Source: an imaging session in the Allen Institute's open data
# A mouse that would not run: how resting visual cortex rebalances, rebounds and divides by depth

This experiment was built for a running mouse. Turning a wheel slid vertical stripes across a screen, and occasional glitches were meant to reveal neurons that compare what the animal sees with what its own movement predicts. This mouse never ran. It moved the wheel for less than 3% of the session, in brief back-and-forth fidgets. The central part of the experiment therefore became 26 minutes in front of an almost motionless vertical grating.

Its primary visual cortex (V1) responded differently before and after that period, although the change seems to have begun earlier. Beforehand, drifting horizontal gratings held the population below its grey-screen level of activity. Afterwards they no longer did, and strictly vertical ones had become the most suppressive. Individual neurons mostly kept their preferences, while something they shared had shifted. That theme runs through the session. Most neurons carried a stable visual preference on top of large shared signals, and the two together produced much that could be mistaken for prediction or surprise.

## The circuit and the experiment

V1 receives the image from the thalamus and passes it to the neighbouring lateromedial area (LM), which sends feedback. Both areas are layered, and both also receive inputs related to arousal and movement. Here 1,962 neurons, 1,033 in V1 and 929 in LM, were imaged about 9.5 times a second for 72 minutes in a male mouse nearly four months old. Each area was sampled at four depths, near 60, 180, 290 and 385 µm. These probably span the top of layer 2 to the border of layers 4 and 5.

The calcium indicator, jGCaMP8s, was concentrated in cell bodies and expressed in excitatory and inhibitory neurons alike. Activity is given as the percentage rise in fluorescence over baseline (ΔF/F), and a "point" is one percentage point of it. Cells are called excited, suppressed or tuned by criteria that about 1% would pass by chance.

A six-minute test series of brief gratings, nearly all drifting, ran before the wheel-coupled period and again, in identical order, after it. During the coupled period the stripes were interrupted 140 times, for 0.35 s each, by a halt, a blank, or a drifting grating rotated by 45° or 90°. Later came gratings shown back to back, gratings at irregular intervals, a replay of prerecorded stripe motion with the same interruptions, a noise movie and small grating patches. Stimulus-specific signals typically began 60–90 ms after a grating appeared, as they should in visual cortex.

## V1 reversed its balance between vertical and horizontal

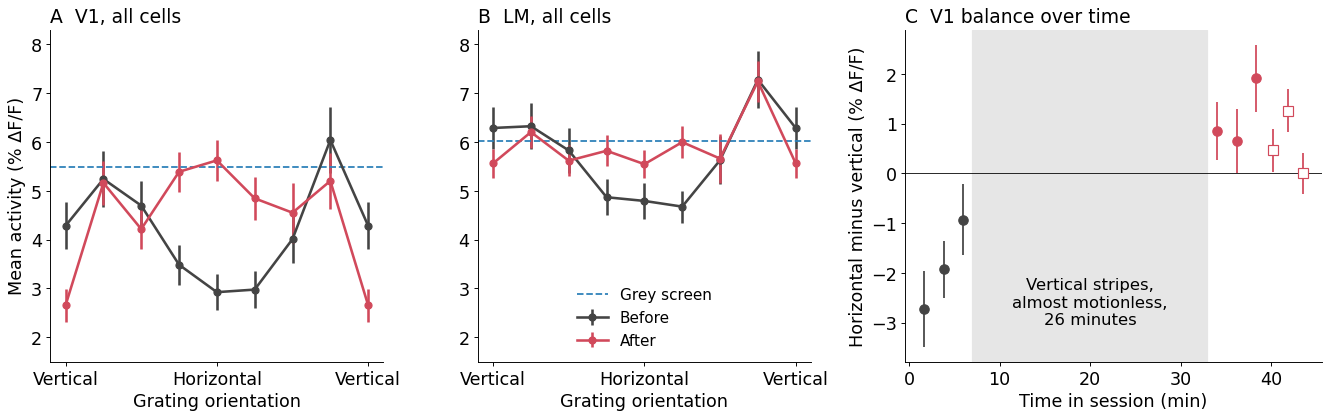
*Mean activity during drifting gratings before and after the vertical stripes. Open squares come from the back-to-back gratings. Bars and bands in all figures are standard errors across trials.*

In the first test series, gratings within 22.5° of horizontal held V1 at 3.1% ΔF/F, well below the 5.7% seen when the screen stayed grey. In the second series the same gratings gave 5.3%, level with grey. Near-vertical gratings moved the other way, from 5.0% to 4.2%, and strictly vertical ones fell from 4.3% to 2.7%. The balance thus swung by 3.0 points toward horizontal, and 82% of V1 neurons moved in that direction. LM swung by 1.4 points, enough to flatten its bias but not to reverse it. Ten minutes later V1 had not returned to its starting state.

The largest change was a gain for horizontal. V1 neurons that preferred it raised their response by half, from 11.7% to 17.7%. Neurons that preferred vertical barely weakened, from 9.8% to 9.1%. A stationary vertical grating, the very pattern the mouse had faced, drove V1 no less afterwards than before (7.3% against 6.5%). Simple fatigue of the stimulated cells fits this poorly. Even neurons with no orientation preference swung by 2.6 points.

Arousal does not explain the reversal, which held at small, medium and large pupil sizes. Fading or focus drift should not single out one orientation. Stray light from the surrounding tissue, the neuropil, could contribute, but half of the swing survived subtracting all of it.

Adaptation to the stripes is the obvious suspect, but the timing does not single it out. V1's vertical bias shrank from about 2.7 to 0.9 points during the first series, before the stripes began, and by then had almost vanished from the spiking inferred from the calcium signal. A steady drift with repeated testing fits the two series as well as a jump across the stripes does, and no comparison period without stripes exists. My guess is that horizontal gratings initially recruited broad inhibition, and that this inhibition weakened with exposure to the test gratings, the stripes or both. That would lift tuned and untuned cells together.

## Individual neurons kept their preferences

Two-thirds of the neurons (66%) were tuned for a grating's orientation or direction in the first series, and 89% of those were still tuned half an hour later. Their preferred orientation moved by a median of 8°, and 78% stayed within 22.5° of where they began.

The movement that did occur was systematic. V1 neurons preferring oblique orientations shifted away from vertical by a median of 12°, and LM neurons by 3°. Between the two halves of a single series, the corresponding shift was under 1°. This looks like each cell retuning, but it disappeared once the average response of the imaging plane was removed. A common change added to largely fixed tuning curves is enough to account for it. In anaesthetised mice, twelve minutes of a drifting grating more often pulled preferences toward the adapting orientation (Jeyabalaratnam et al., 2013), so the direction seen here is not a general rule.

Preference had almost no map. With the shared response set aside, neighbours 20–50 µm apart had tuning curves correlated at only 0.01–0.02, barely above distant pairs. Depth mattered much more. Only 30% of neurons in the two shallowest planes were tuned, against 72% below, resembling the rise in responsiveness with depth reported by O'Herron et al. (2020). The likely basis of the stable preferences is each cell's own set of excitatory inputs, presumably little altered in half an hour.

## Gratings suppressed the population, and the rebound mimicked anticipation

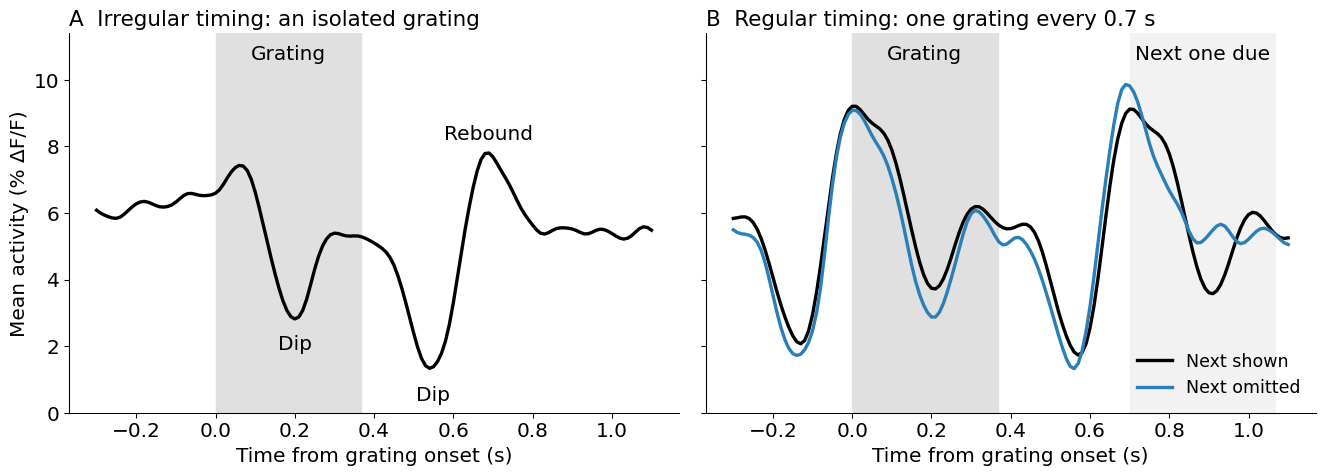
*Mean activity of all neurons around a full-screen grating. The rebound comes at the same moment whether or not another grating can be expected then.*

A full-screen drifting vertical grating appearing on grey suppressed far more cells than it excited. At 0.2 s after onset, 45% of neurons were below their preceding level and 8% were above it. Inferred spiking fell by 37%. Small patches near the cells' receptive fields did the opposite, exciting 25% and suppressing 5%. Surround suppression, the well-known inhibition recruited by large stimuli, probably explains the difference, although the patches also had finer and faster stripes.

The grating's disappearance caused a second, deeper dip about 0.17 s later. The population then rebounded, peaking a little over 0.3 s after the grating ended.

In the regular test series the gap between gratings happened to be 0.33 s. The population therefore reached its highest activity exactly when the next grating was due, and it did so even when that grating was omitted. This looks like a cortex that has learned the rhythm. But the peak came 0.69 s after the previous onset on omission trials, and 0.68 s after it when the timing was irregular and no grating followed for a long while. Broadly the same neurons took part in both cases (correlation across cells, 0.58).

The rebound was larger before omissions than under irregular timing, 6.5 against 4.4 points from trough to peak, which might leave room for expectation. However, the irregular series used only one vertical grating, and that grating gave just 3.9 points in the regular series. The simplest account is inhibition triggered by the end of the stimulus, followed by release.

The rebound was not a fixed reflex. It was nearly absent for the first 20 seconds of the session, and later fell to half its usual size when the pupil was widest, so it may depend on calm as well as familiarity. Visual stimuli are known to evoke 3–5 Hz oscillations in mouse V1, especially once they are familiar (Einstein et al., 2017; Gao et al., 2021). The dip and rebound may be one cycle of that rhythm, which imaging at this speed cannot properly resolve.

## A rare rotation drove the cells tuned to it, then quietened the population

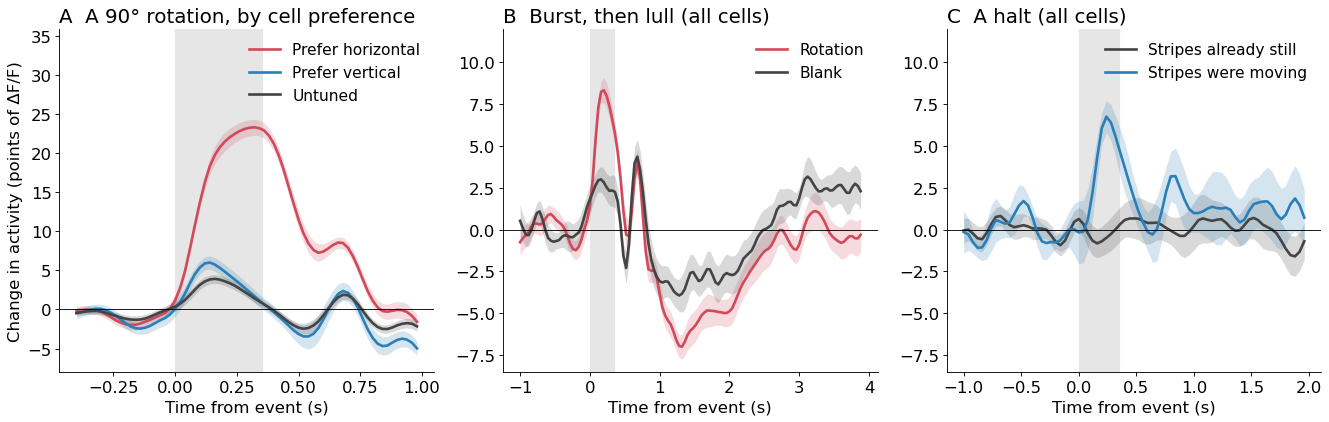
*Left, a 90° rotation of the motionless stripes, to horizontal, in three groups of neurons. Middle, isolated 45° and 90° rotations, and blanks. Right, halts during the wheel-coupled period (grey) and during replayed motion (blue). Shading marks the event.*

Against the motionless stripes, a 90° rotation excited 35% of neurons, a 45° rotation 26% and a blank 19%. The rare horizontal grating drove the population to 12.5% ΔF/F, against 4.1% for the same grating in the test series.

The burst was largely selective. Horizontal-preferring neurons rose 21 points above their preceding level, compared with about 12 points above grey in the test series. Vertical-preferring and untuned neurons gave only a brief transient and averaged a rise of 1–2 points. What they lacked was their usual suppression, for in the test series the same grating held them about 6 and 3 points below grey. All three groups were therefore more active than usual, and the pattern across cells remained close to the ordinary response to that grating (correlation 0.78).

The extra activity could signal novelty. It could equally reflect less adaptation and less inhibition at onset, because rotations came seconds apart and replaced one pattern with another, while test gratings came every 0.7 s on grey.

A lull followed that lasted much longer than the event. Activity was lowest 1.3 s after the rotation began and recovered by about 2.6 s. It appeared on 34 of 37 isolated trials and suppressed 49% of neurons, including 73% and 81% in the two deeper V1 planes. Inferred spiking fell by 43% overall. The wheel was still and the pupil narrowed by only about 2%. Blanks left a lull about half as deep, so it did not require a new orientation.

The lull was not the exhaustion of cells that had just fired. Neurons that had not joined the burst fell by 5.9 points, at least as much as the 4.7 points of those that had. Slow inhibition across the network, or a pause in thalamic drive, would fit. The effect may also depend on context. During replayed motion it followed the 45° rotations but not the 90° ones, though there were only eight of each.

## Neurons that answered a halt preferred slow stripes

A halt of visual flow during running is the classic test for a prediction error (Keller et al., 2012). Here the stripes were nearly always still already, so a halt changed nothing on the screen. It excited 0.9% of neurons, which is chance.

During the replay the stripes moved at about two cycles per second while the mouse sat still. Halts now excited 14% of neurons, although no running predicted any flow. Two independent observations identify these cells. First, the more a neuron had favoured stationary over drifting vertical gratings in the test series, the more it answered the halt (correlation 0.53). Second, when the replayed motion happened to slow almost to a stop, the halt-responsive neurons rose by 12.5 points and the rest by 1.3.

A preference for slow or stationary patterns can thus account for much of a halt response, as Muzzu and Saleem (2021) argued. The estimate rests on seven halts and twelve brief slowdowns. It says nothing about whether running would add a true error signal.

## At rest, activity was shared by depth across areas

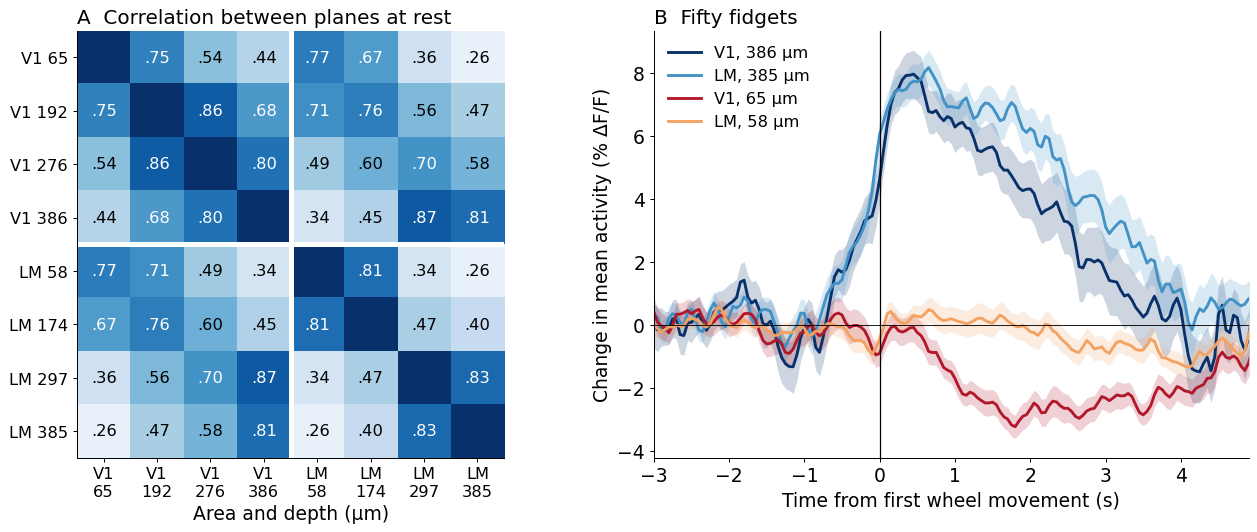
*Left, correlations between the mean activity of imaging planes during 18 minutes of stillness in front of the unchanging stripes. Right, the deepest and shallowest planes around spontaneous movements.*

With nothing happening on the screen, the population still swung between bursts and pauses. Its 1–3 Hz fluctuations were 2.3 times larger when the pupil was smallest than when it was largest, and they tracked pupil size closely (rank correlation −0.80). This is the familiar synchronised state of low arousal.

The fluctuations were not uniform through the cortex. The shallowest planes of V1 and LM correlated at 0.77 and the deepest planes at 0.81. Yet the top and bottom of V1, only about 320 µm apart, correlated at 0.44, and the top and bottom of LM at 0.26. Deep V1 had more in common with deep LM than with the top of its own column. In LM the division was abrupt, falling between 174 and 297 µm, whereas V1 changed gradually.

This arrangement held in each quarter of the rest period, in inferred spiking, and after removing each cell's neuropil signal. Light leaking between planes cannot produce it, since the matching planes lay in different areas and were scanned at different instants. Accounting for pupil size narrowed the gap without closing it: top and bottom then correlated at 0.58 in V1 and 0.40 in LM.

Sideways distance had a weaker effect. Correlations between single V1 neurons fell from 0.13 for neighbours to 0.10 beyond 300 µm, and in LM from 0.09 to 0.06. The pattern suggests two broad sheets of shared input, one superficial and one deep, each spanning both areas. Layer-specific connections between V1 and LM could create them, and so could common thalamic or neuromodulatory input.

## Deep neurons became active before the wheel moved

The 50 fidgets, each lasting about two seconds, also separated deep from superficial cells. The deepest planes began to rise about 0.6 s before the wheel first moved and had reached two-thirds of their peak by that moment. Before any wheel movement, 19% of the deepest neurons were already excited, against 3% of the shallowest. The pupil lagged behind. It had widened by only 1% at movement onset and peaked at 37% about two seconds later.

During the fidget, 59% of the deepest neurons were excited and 8% suppressed, and their inferred spiking nearly doubled. The top of V1 did the reverse, more slowly, with 52% suppressed, 5% excited and inferred spiking down by about 30%. The top of LM showed no net change. The two superficial populations, closely coupled at rest, thus seemed to part company, although the tissue shifted during those same seconds and may have exaggerated the dimming in V1.

The deep response also occurred when the wheel had no control over the screen, so it did not depend on the mouse moving the stripes. The early rise was clear in those 32 fidgets, but weaker and not significant in the 18 made during the coupled period. The eye shifted in about nine of ten fidgets, which could add a visual response once movement began, but eye and brain motion are poor explanations for a rise that precedes them. An arousal or motor-related input that reaches the deeper layers first is the probable cause. Whisking or postural changes might have preceded the wheel, so the lead does not establish motor planning.

## What this session adds

These results come from one mouse on one day, with excitatory and inhibitory cells mixed, and none of the proposed mechanisms was tested directly. Within those limits, the resting cortex showed three things that resemble prediction: a peak when a stimulus was due, a large response to a rare stimulus, and a response to halted flow. The first is explained by a rebound and the third largely by speed preference. The second was a stronger version of the ordinary tuned response without the usual suppression of other cells, and may or may not signal novelty. The clearest change was slower. Over about 40 minutes of gratings, most of them vertical, V1 stopped being suppressed by horizontal ones, while its neurons still preferred much what they had before.

